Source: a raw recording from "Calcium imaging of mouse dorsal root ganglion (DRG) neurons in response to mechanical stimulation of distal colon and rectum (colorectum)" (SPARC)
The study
The authors record mouse DRGs ex vivo, still connected to the colorectum, in 32–34°C Krebs solution. They apply distension, mucosal shear and then chemicals to the colorectum, to characterise the chemosensitivity of its afferents and locate them among the ganglia.

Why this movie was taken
It is one of many recordings collected across ganglia and stimuli, not chosen for its content. It shows an L6 ganglion of a 17.5-week female (zymosan group); VGLUT2 neurons express GCaMP6f, brighter when calcium rises. The stimulus, inferred from the file name, is probably graded distension (15 to 60 mmHg); onset times are not recorded. Top: widefield fluorescence, reduced in size. Bottom: same field, aligned, each spot's rise over baseline relative to its surroundings (black none, white 4%), lightly smoothed. Changes shared by the whole field are hidden there; focus shifts, movement, debris or dust can light it up. Only a small share of neurons serve the colon. 175 frames, one in 12 of 2100, cover about 35 s (timed from this mouse's other recordings), so brief events can be missed. Scale unknown.

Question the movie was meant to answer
Do any cells in this ganglion change calcium during the recording, and if so which, when and for how long?

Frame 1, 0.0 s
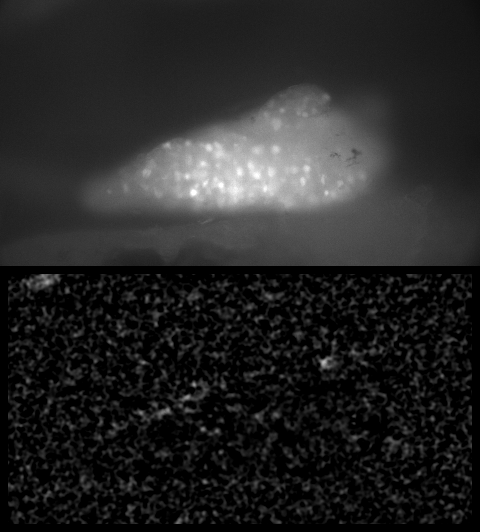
This L6 dorsal root ganglion holds the cell bodies of sensory neurons, each sending one axon branch to the periphery and one to the spinal cord. GCaMP6f is in the VGLUT2 neurons, a glutamatergic group that includes most nociceptors, so the bright round spots are somata packed through the main body and a smaller lobe on one flank. Their resting brightness mixes sensor level, depth and resting calcium, so a bright soma is not necessarily active. When the colorectum is stretched, mechanosensitive endings fire; spikes that invade the soma open voltage-gated calcium channels, and GCaMP6f should brighten within a fraction of a second and fade over about a second after firing stops. The probable distension would test which few somata serve the colon; zymosan, an inflammatory agent, may have sensitised them.

At this moment the ganglion appears largely quiet, with most somata showing no rise above background. A faint rise sits at the tip of the small lobe, next to a bright soma, and weaker ones run along the ganglion's upper margin. Because these follow edges, and a similar patch lies outside the ganglion, slight tissue movement or defocus is likelier than firing. A response should instead be soma-shaped and transient.

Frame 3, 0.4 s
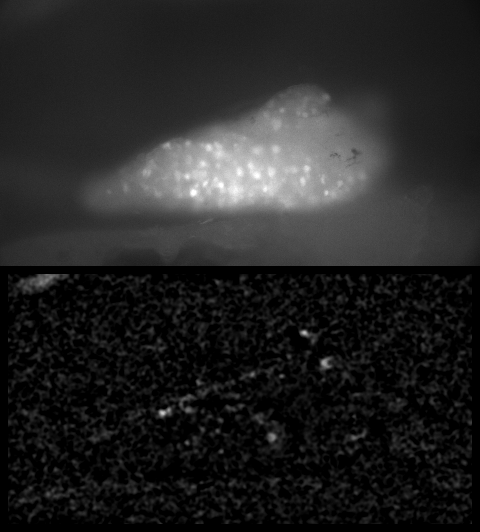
One small spot at the upper margin, on the outer side of a bright soma, is the likeliest place where calcium is rising. It climbs by about 2–2.5% relative to its surroundings between 0.0 and 0.4 s, as a compact round spot, while a neighbouring margin soma stays flat. That size and speed fit a few spikes letting calcium in through voltage-gated channels, which GCaMP6f would report within about 0.2 s. Nothing shows that the gut has been stretched yet, so spontaneous firing, perhaps favoured by zymosan, is the natural reading; the faint rise along the rest of that edge still looks like displacement.

A soma in the middle of the main body also brightens, but a spot just outside the lobe, where no soma is visible, brightens with it over the same two steps. Two distant places changing together, one of them without a neuron, suggest moving material rather than firing. The rise at the lobe tip is a crescent hugging one soma, which again does not look like a filled, active cell. Most somata remain quiet.

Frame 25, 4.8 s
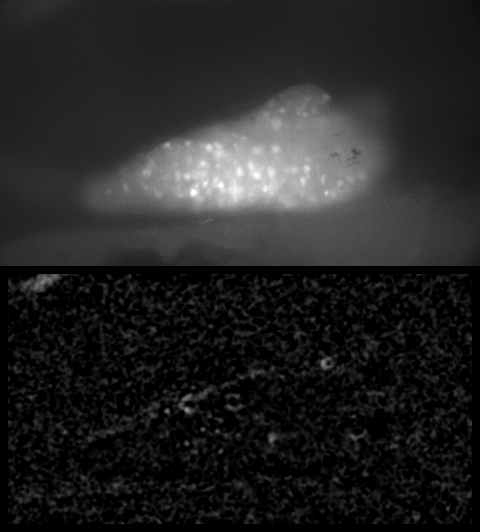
The upper-margin spot completes what looks like one short burst of firing. Its signal peaks at 0.4–0.6 s, falls to half within about a second and is back near baseline by 2.4 s. A fast rise and a slower, smooth fall in one place fit spikes admitting calcium that the cell then clears, and the rings and crescents elsewhere do not follow that course. Spontaneous calcium transients of this kind have been imaged in mouse DRG neurons during inflammatory pain (PMC11017743), so zymosan may promote them here.

The central soma probably is not firing. Its rise is up until 1.0 s, gone by 1.6 s, back by 3.4 s and weaker at 4.8 s, and the spot outside the lobe appears and leaves with it. While the central soma is dark, that outside spot lies slightly displaced and a different mid-body soma is bright. Something moving over the tissue would produce this exchange; two neurons clearing calcium would not.

The lobe-tip crescent becomes a ring around a dark centre and slowly weakens, as a focus drift would produce. The outlines near the upper margin are probably dust in the optics, because the same rings lie over a different animal's ganglion.

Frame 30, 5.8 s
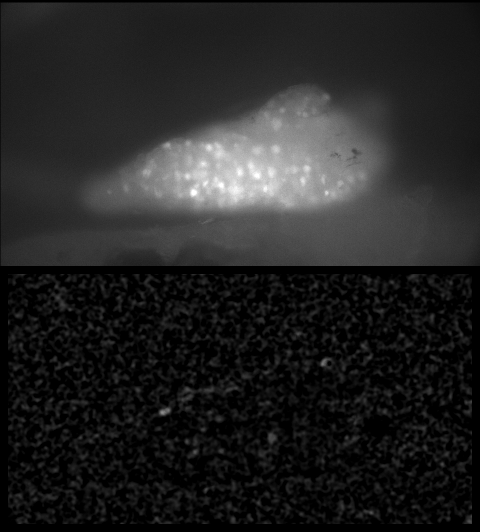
The whole ganglion shifts at 5.6 s, by roughly a quarter of a soma's width, which may mark the colorectum being stretched. In this ganglion's other distension recordings the tissue moves at nearly the same moment, as a nerve tugged by the filling gut could make it do. The arcs near the margin somata and the patch outside the ganglion fade in the same steps, because those features stay with the optics while the tissue moves beneath them.

The upper-margin spot that was active at the start brightens again, from 5.4 s and most at 5.6 s. A new burst, perhaps triggered by the stretch, is possible, but the rise coincides with the jump itself, so displacement of a small spot at the tissue edge could also produce it. A soma-like decay while the tissue is still would favour firing.

The central soma remains modestly raised, with a weak partner outside the lobe, so moving material remains likelier there than continued discharge. The lobe-tip ring weakens but stays hollow, still arguing against firing.

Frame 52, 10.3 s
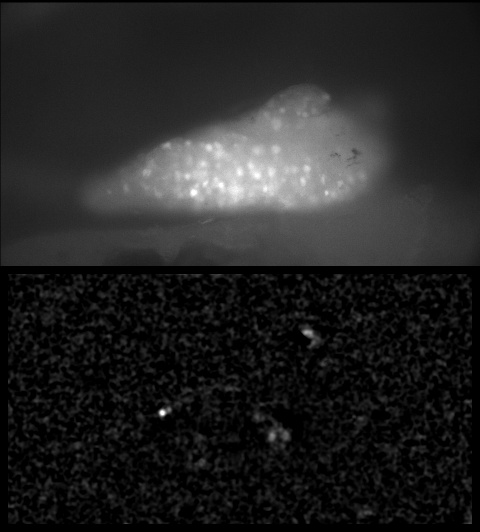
The upper-margin spot now gives a stronger and longer calcium signal while the ganglion lies still in its shifted position. It nearly vanishes around 6.4 s, climbs from 7.0 s to almost 7% above its quietest level at 8.2 s, falls smoothly to about 1.5% by 9.3–9.5 s and rises again to about 5% by 10.1 s. The tissue hardly moves vertically over that time and a neighbouring margin soma stays flat, so displacement explains the signal poorly. Repeated spikes admitting calcium, with clearance between bouts, fit better. The spot is only about half as wide as an in-focus soma and sits at the outer side of a bright one, so it could be a small neuron or part of a cell. Because it was active before the shift at 5.6 s, its firing cannot be assigned to stretch.

The mid-body group that brightens from 9.7 s, becoming two distinct soma-sized spots by 10.3 s, is probably not firing together. The spot outside the lobe brightens over the same steps and a dark patch forms beside the somata. At 6.6 s, when the outside spot lay in its other position, the central soma was dark. This exchange again suggests material moving over the tissue. The lobe-tip outline fades further.

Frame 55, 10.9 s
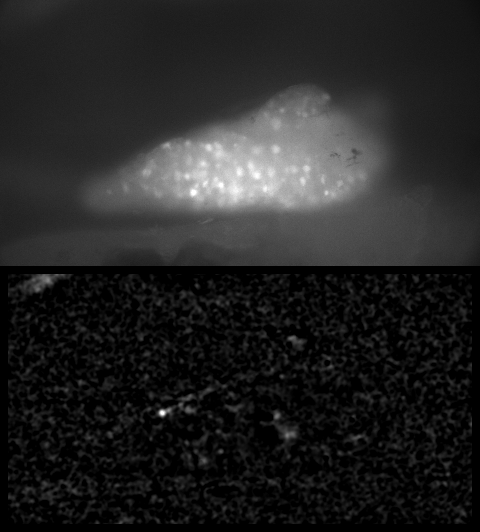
The ganglion slips back to its starting position at 10.7 s, about 5 s after it shifted. Earlier recordings of this preparation used stepped distensions of 15, 30, 45 and 60 mmHg lasting 5 s each (PMC6513768), so this looks like the release of a first, gentle stretch. The line along the ganglion edge, the arcs and the distant patch reappear as the tissue returns, since they mark its resting position against the optics.

The upper-margin spot stays strongly raised, at about 6%, on both sides of that slip. A signal made by displacement should have jumped with it, so continued discharge at this site becomes more likely.

The mid-body group does not behave like firing neurons. The central soma loses its signal between 10.5 and 10.9 s, a different nearby soma brightens, a dark patch moves from one side of the group to the other, and the spot outside the lobe shifts at the same step. Calcium clearance would dim each soma in place; it would not carry a dark region across them. Moving material is the better explanation.

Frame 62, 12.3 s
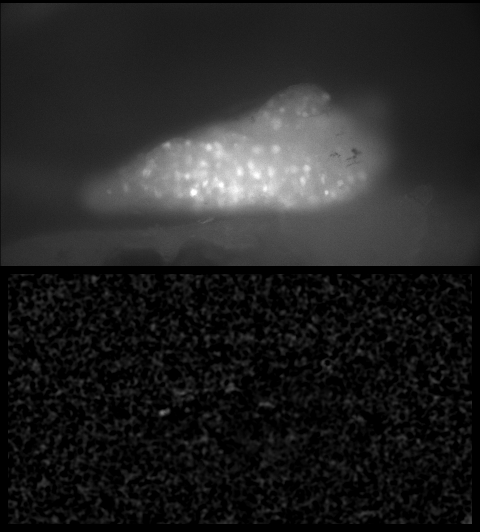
The upper-margin spot clears its calcium while the tissue lies still. Its signal falls smoothly from about 6% at 10.9 s to 2.4% at 11.9 s and is almost gone by 12.3 s. The ganglion keeps its resting position until 12.1 s, so this decline is not a by-product of movement; a decay over about a second is what GCaMP6f should show after firing stops.

At 12.3 s the ganglion jumps away from rest again, slightly further than at 5.6 s, probably as a second and stronger distension begins. The edge line, the arcs and the patch outside the ganglion vanish at this step because the tissue has moved off the position where the optics produce them. The blank picture is therefore the start of a displacement rather than a return to quiet.

The central soma and the spot outside the lobe exchange places together once more: both are in their alternate form until 11.5 s, back at 11.9–12.1 s and fading at 12.3 s. Shared timing with a spot that has no soma argues against firing in the mid-body, including the bouts suspected before 5 s.

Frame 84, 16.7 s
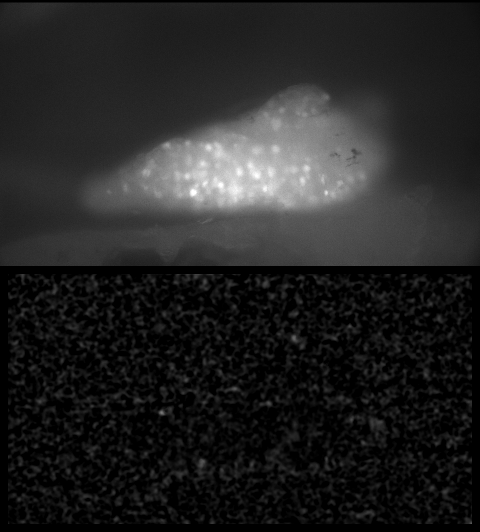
The upper-margin spot fires in clear bouts while the ganglion stays in its second displaced position. After smaller rises around 12.5–12.9 and 13.7 s it is silent at 14.3 s, jumps by about 4.5% within 0.2 s, decays through 15.5 s, jumps again at 15.9 s and is falling through 16.7 s. The tissue holds steady from 14.1 s, so these fast rises and slow falls fit repeated bursts followed by calcium clearance better than repeated displacement.

A diffuse signal also appears at the ganglion's far end. It reaches about 1–1.4% by 12.9–13.1 s, roughly 0.6–0.8 s after the ganglion jumped, then holds and fades to around 1% by 16.7 s. No soma is visible there and dark debris lies nearby, but a deep, defocused neuron driven by a second, stronger stretch would give a broad, weak spot like this.

The mid-body soma lit by 13.7 s is not a lasting response. It dips at 14.7 and 15.7 s, recovers each time, and is lost at 16.7 s, and the spot outside the lobe shifts away and back in the same steps. Moving material explains this better than discharge.

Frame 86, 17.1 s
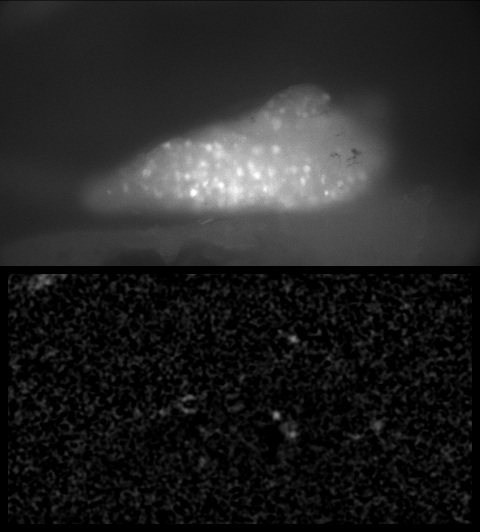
The ganglion returns to its starting position at 17.1 s, probably because the second stretch has been released about 5 s after it began. As it does so, bright arcs reappear near the upper margin and the patch outside the ganglion returns; these mark the resting position against the optics and say nothing about calcium. The upper-margin spot is fading over the same steps, from about 3% to 1%, but that fall had begun before the tissue moved, so it still fits calcium being cleared after the last bout.

Two neighbouring mid-body somata brighten by 16.9–17.1 s, one compactly and one broadly, with a dark patch forming beside them. Spikes in two cells would not darken the adjoining tissue. The spot outside the lobe had moved to its other position at 16.7 s, just before, as it did when the same pair lit at 10.9 s, so material moving over the tissue remains the better explanation.

The far-end signal is still present and shows no abrupt change with the shift. Most somata remain at baseline.

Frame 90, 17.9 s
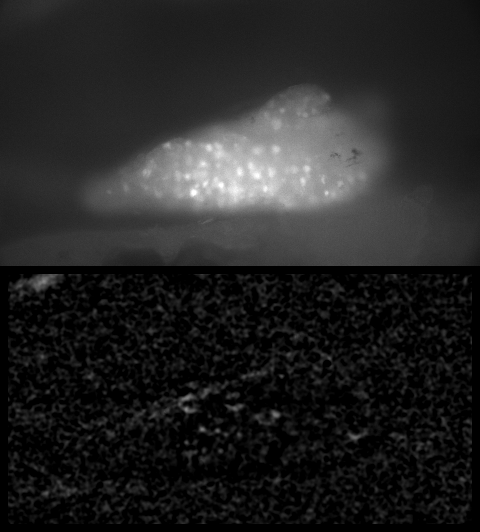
The ganglion is back at its starting position and stays there, so the tracery of new signal describes the resting alignment rather than somata filling with calcium. The line along its upper margin, the arcs near the margin somata and the patch outside the ganglion all strengthen from 17.3 s and then persist; the rings lie at the same places over a different animal's ganglion, as dust in the optics would. Spikes would raise calcium throughout a soma, not on one rim of many cells at once.

The far-end signal behaves differently: with the tissue still, it declines gradually, from about 1.6% to 0.8%. A slow fall after the probable release of the stretch is what a neuron clearing calcium would show, although no cell body can be seen there. The upper-margin spot is quiet.

The mid-body pair holds through 17.7 s and weakens by 17.9 s, the broader spot almost vanishing, as the dark patch shrinks and the spot outside the lobe also fades. Their shared ending again favours moving material over a discharge in either cell.

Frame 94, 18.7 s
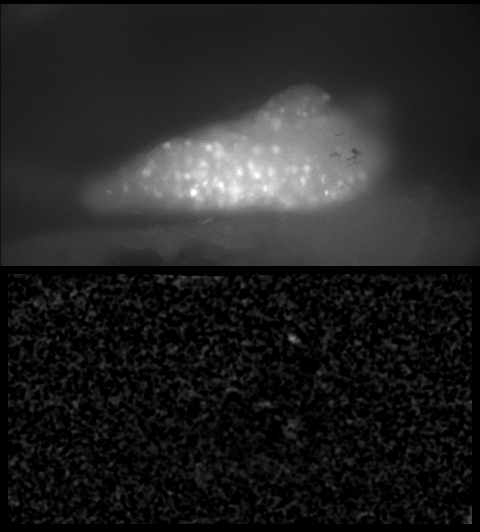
The ganglion jumps away from rest at 18.7 s, further than in either earlier shift, which probably marks a third and stronger distension. The margin line, the soma arcs and the patch outside the ganglion disappear at this step, because they belong to the resting position; the blank field is the beginning of a displacement, not tissue settling or neurons falling silent together. The rhythm supports a stepped stimulus: each shift so far has lasted about 5 s, with roughly 1.5 s of rest between.

Before the jump the far-end signal continues its slow decline, to about 0.4–0.7% at 18.3–18.5 s, while the tissue is still. The upper-margin spot remains quiet through 18.7 s.

In the mid-body one soma fades as a neighbour brightens, holds to 18.3 s and is lost by 18.7 s. The spot outside the lobe makes the matching exchange, faint at 18.1–18.3 s and strong in its other position at 18.7 s, so moving material again accounts for it. Apart from the fading far-end signal, nothing resembles a calcium response here.

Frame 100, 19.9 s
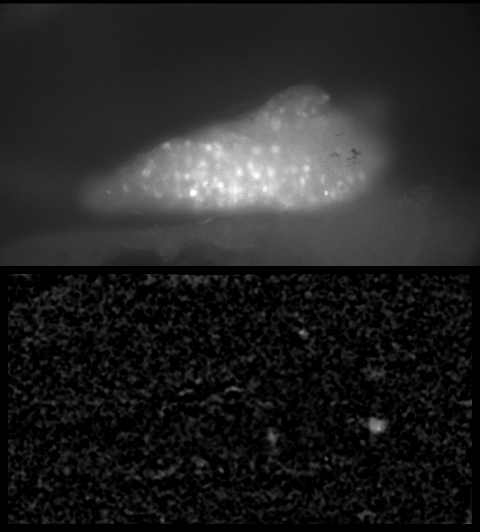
A larger signal builds at the ganglion's far end, in the place that brightened during the previous displacement. It grows from about 0.8% at 18.7 s to 3% by 19.7–19.9 s, taking a full second although the ganglion reached its new position within one step. At another point on the ganglion's edge, displacement alone produces a rise that is complete within about 0.2 s. A slow, graded rise that is stronger with a stronger probable stretch would fit a deep, defocused neuron firing throughout the stimulus. No soma is visible beneath it and dark debris lies close by, so this remains a candidate.

The upper-margin spot brightens at 18.9 s, holds to 19.3 s, weakens at 19.5 s and partly recovers by 19.9 s. Because this rise starts with the jump itself, a burst triggered by stretch and a small displacement at the tissue edge cannot be separated.

In the mid-body, the diffuse patch fades and one soma brightens from 19.5 s, while the spot outside the lobe disappears and returns displaced over the same steps. This is the exchange seen throughout, and moving material explains it best.

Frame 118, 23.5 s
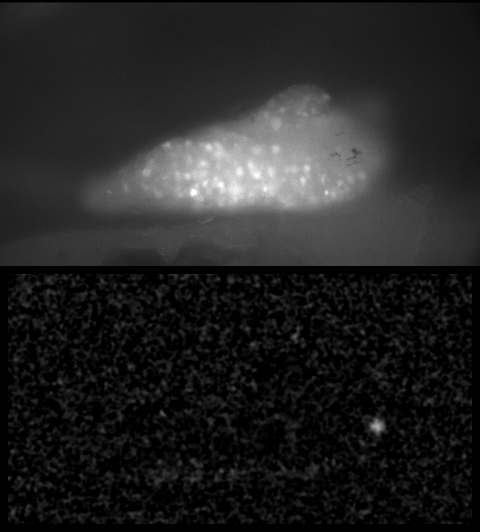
The upper-margin spot now gives its cleanest calcium transient. It is silent at 21.5 s, jumps by about 4.5% within 0.2 s, peaks at about 7% at 22.1 s, falls to 3% by 22.9 s and is mostly gone at 23.5 s. The ganglion stays displaced throughout with hardly any drift, and a neighbouring margin soma does not brighten, so a burst of spikes followed by calcium clearance fits much better than movement. The spot is small and lies on the outer side of a bright soma, so it could be a small cell or part of one. It begins about 3 s after the ganglion's jump at 18.7 s and resembles the bursts seen before any shift, so it looks spontaneous rather than stretch-driven.

The far-end signal holds at about 3–3.5% for the whole displacement. A sustained plateau during a maintained stretch is what a slowly adapting stretch-sensitive neuron would give; displaced debris is not excluded.

The mid-body signal is lost, returns displaced and shifts again several times, each time with the spot outside the lobe. That exchange has no consistent relation to the upper-margin bursts, so the two have different causes.

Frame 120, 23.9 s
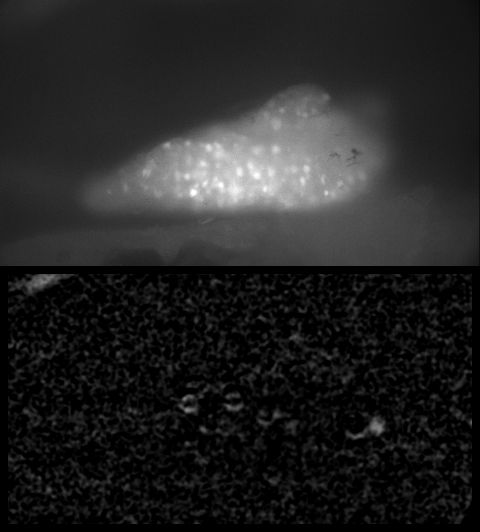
The ganglion returns to its starting position at 23.7 s, probably as the third stretch ends, and no soma clearly starts firing. Two ring-shaped patterns in the upper body, a crescent near the far end and the patch outside the ganglion reappear at this step. They appeared at each earlier return and lie in the same places, as fixed dust in the optics would, so they carry no information about calcium.

The far-end signal dims from about 3.1% to 2.5% but survives the return. An object lit only by the tissue's displacement should have vanished at once, as the other displacement signals did; a cell whose firing has ended would instead lose its calcium gradually. This supports a deep neuron somewhat more than debris.

The upper-margin spot keeps only the tail of its transient, with no new rise.

In the mid-body, small spots flank a dark patch at 23.7 s and weaken by 23.9 s along with the spot outside the lobe, again suggesting moving material rather than firing.

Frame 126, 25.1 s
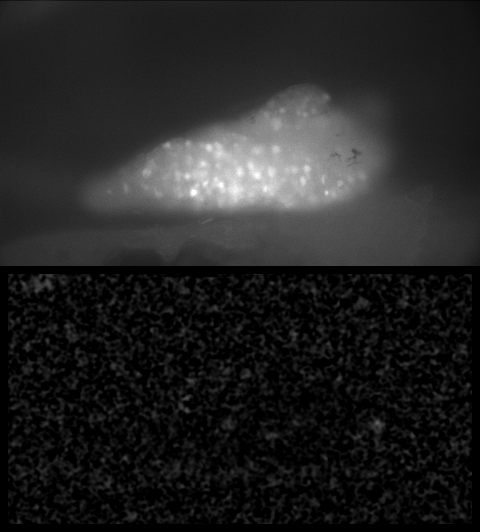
The far-end signal fades slowly while the ganglion rests. It falls from about 2.5% at 23.9 s to 1.4% at 25.1 s, and the tissue keeps its starting position until 24.9 s, so movement does not drive this decline. A gradual loss after the probable stretch has ended fits a deep neuron slowing its firing and clearing calcium, as in the previous rest. The dark debris nearby and the absence of a visible soma keep it a candidate.

One mid-body soma brightens compactly at 24.3–24.5 s and then weakens, but the spot outside the lobe rises with it at 24.1–24.3 s and fades from 24.7 s. That partnership has held through the recording, so moving material is likelier than a few spikes in this cell.

Between 24.9 and 25.1 s the margin line, the arcs, the crescent and the distant patch collapse together. The ganglion is starting to leave its resting position, as it did at 12.3 and 18.7 s, so this blank moment is the first sign of a fourth displacement rather than the tissue settling. The upper-margin spot stays quiet.

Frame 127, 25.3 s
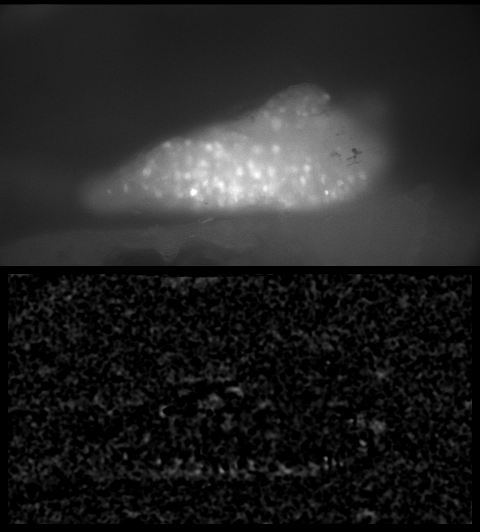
The ganglion is pulled abruptly, further than at any earlier step, by nearly half a soma's width. The new signals trace that movement rather than neurons starting to fire: within 0.2 s a broken row of small spots lights along its lower margin, a crescent appears beside an upper-margin soma and another arc lies on the upper edge where no distinct soma is visible. Spikes would fill separate somata with calcium, not brighten rims and a whole border at once. In the raw field the somata soften and the debris smears, as movement or a focus shift would cause.

The colorectum pulling on its attached nerve is the best explanation for the jolt. It comes as the fourth displacement in a regular series, and this ganglion's other distension recordings show the same four-step timing, whereas its shear recording on the same focal plane does not. It is therefore probably the start of the highest pressure.

The far-end signal is faint, at about 2%, and has not yet clearly risen. The mid-body soma that brightened at 24.3 s is not distinct. A weak calcium response could be masked during the jump.

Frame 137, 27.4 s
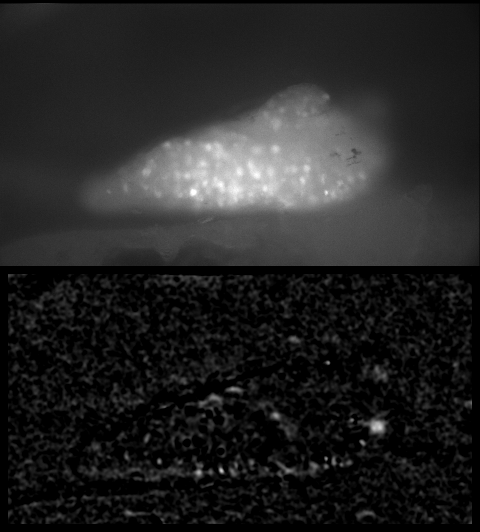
The far-end signal rises to its highest level yet as the ganglion is held in its fourth and largest displacement. It grows from about 2% at 25.3–25.5 s to 3.8% at 25.9 s and then plateaus near 4%, higher than in the two previous displacements. A signal that is larger with each probable pressure step and sustained through it is how a stretch-sensitive neuron encodes distension. Displacement also grows with each step, so the grading alone does not prove firing; the slower falls after the second and third displacements are the stronger evidence. A deep, defocused neuron is the leading explanation, and no soma is visible.

The spots along the lower margin, the upper-margin arcs and a point on the lobe-tip soma strengthen by 25.7 s and then barely change. A steady offset of the tissue explains these better than separately firing cells.

The upper-margin spot brightens to about 3% at 25.5 s and fades over the next 2 s. Its rise again coincides with the jump, so firing and movement cannot be separated.

In the mid-body, a faint streak gives way by 27.2–27.4 s to a compact spot on a different soma as the spot outside the lobe moves to its other position, the familiar exchange caused by moving material.

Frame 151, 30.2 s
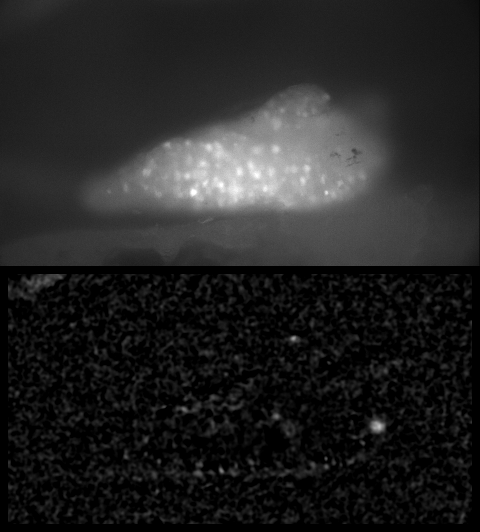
The ganglion returns to its starting position at 30.2 s, about 5 s after the fourth jump, probably because the strongest stretch has been released. The upper-margin arcs and the row of spots along the lower margin hold almost unchanged until then and drop to faint remnants in one step. Separately firing neurons would not lose calcium together like this, so those signals came from displacement.

The far-end signal holds near 4% throughout the displacement and survives the return, falling only to 3.3%. At another point on the ganglion's edge the signal drops by more than half in the same step, as displacement predicts. The persistence of the far-end signal therefore argues for calcium still raised in a deep, defocused cell, though debris that has moved cannot be ruled out.

The mid-body soma's compact signal is lost by 27.8 s and recurs at 28.6–28.8 and 30.2 s. Each time, the spot outside the lobe is in the same alternate position, and a tail or a dark patch accompanies the soma. Moving material explains this better than repeated bursts. The upper-margin spot is silent.

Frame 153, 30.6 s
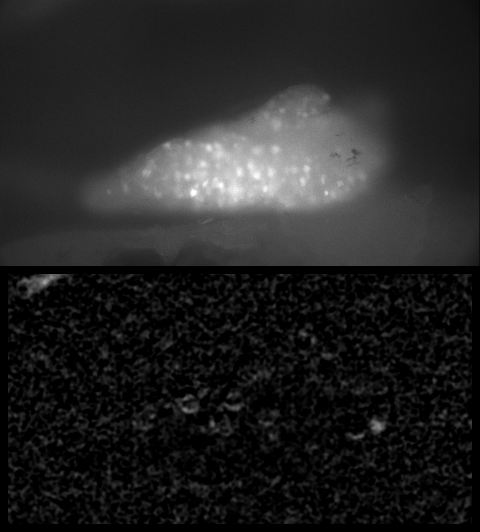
The ganglion stays at its starting position, and no soma clearly starts firing. The remnants along the lower margin vanish, while two ring-shaped patterns in the upper body, the crescent near the far end and the patch outside the ganglion strengthen and persist at 30.6 s. These return each time the tissue comes back to rest, so they are fixed features of the optics and not a new displacement or a calcium response.

The far-end signal stays in place and dims, from about 3.3% to 2.6%, although the tissue has already stopped moving. This repeats its behaviour after the previous displacement and fits a deep neuron clearing calcium after the probable stretch better than an object lit by displacement. The crescent beside it is part of the resting pattern rather than evidence of debris being moved.

The mid-body soma's signal weakens by 30.6 s. Calcium clearance after a few spikes could take this long, but the spot outside the lobe fades over the same steps, so moving material remains likelier.

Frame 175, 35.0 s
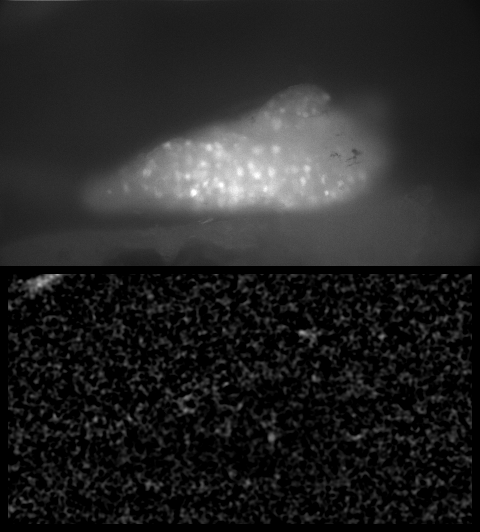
The far-end signal fades in place over about 1–2 s while the ganglion rests. It falls from 2.6% at 30.6 s to about 1.5% by 32.0 s, leaving a weak, noisy remainder of roughly 1%, and the surrounding rings and distant patch persist unchanged. A decline this slow, after the tissue has already returned, fits a deep neuron clearing calcium once a strong stretch ends. No soma is visible, so moved debris stays possible.

The upper-margin spot gives one more transient, rising from 32.6 s to about 4.5% at 32.8–33.0 s and falling to 1% by 33.6 s. It starts while the tissue is still and no stretch is apparent, as its first burst did, which supports spontaneous firing.

The mid-body soma is bright from 31.4 to 33.0 s, lost at 34.2–34.6 s while its neighbours brighten, and bright again at 35.0 s. The spot outside the lobe makes the same exchange, though it is weaker around 32.0 s, so moving material remains the likelier cause.

Over the recording most somata stay at baseline. The upper-margin spot is the best evidence of firing, the far-end signal the best candidate for a response to stretch, and the mid-body signals are probably not neuronal.

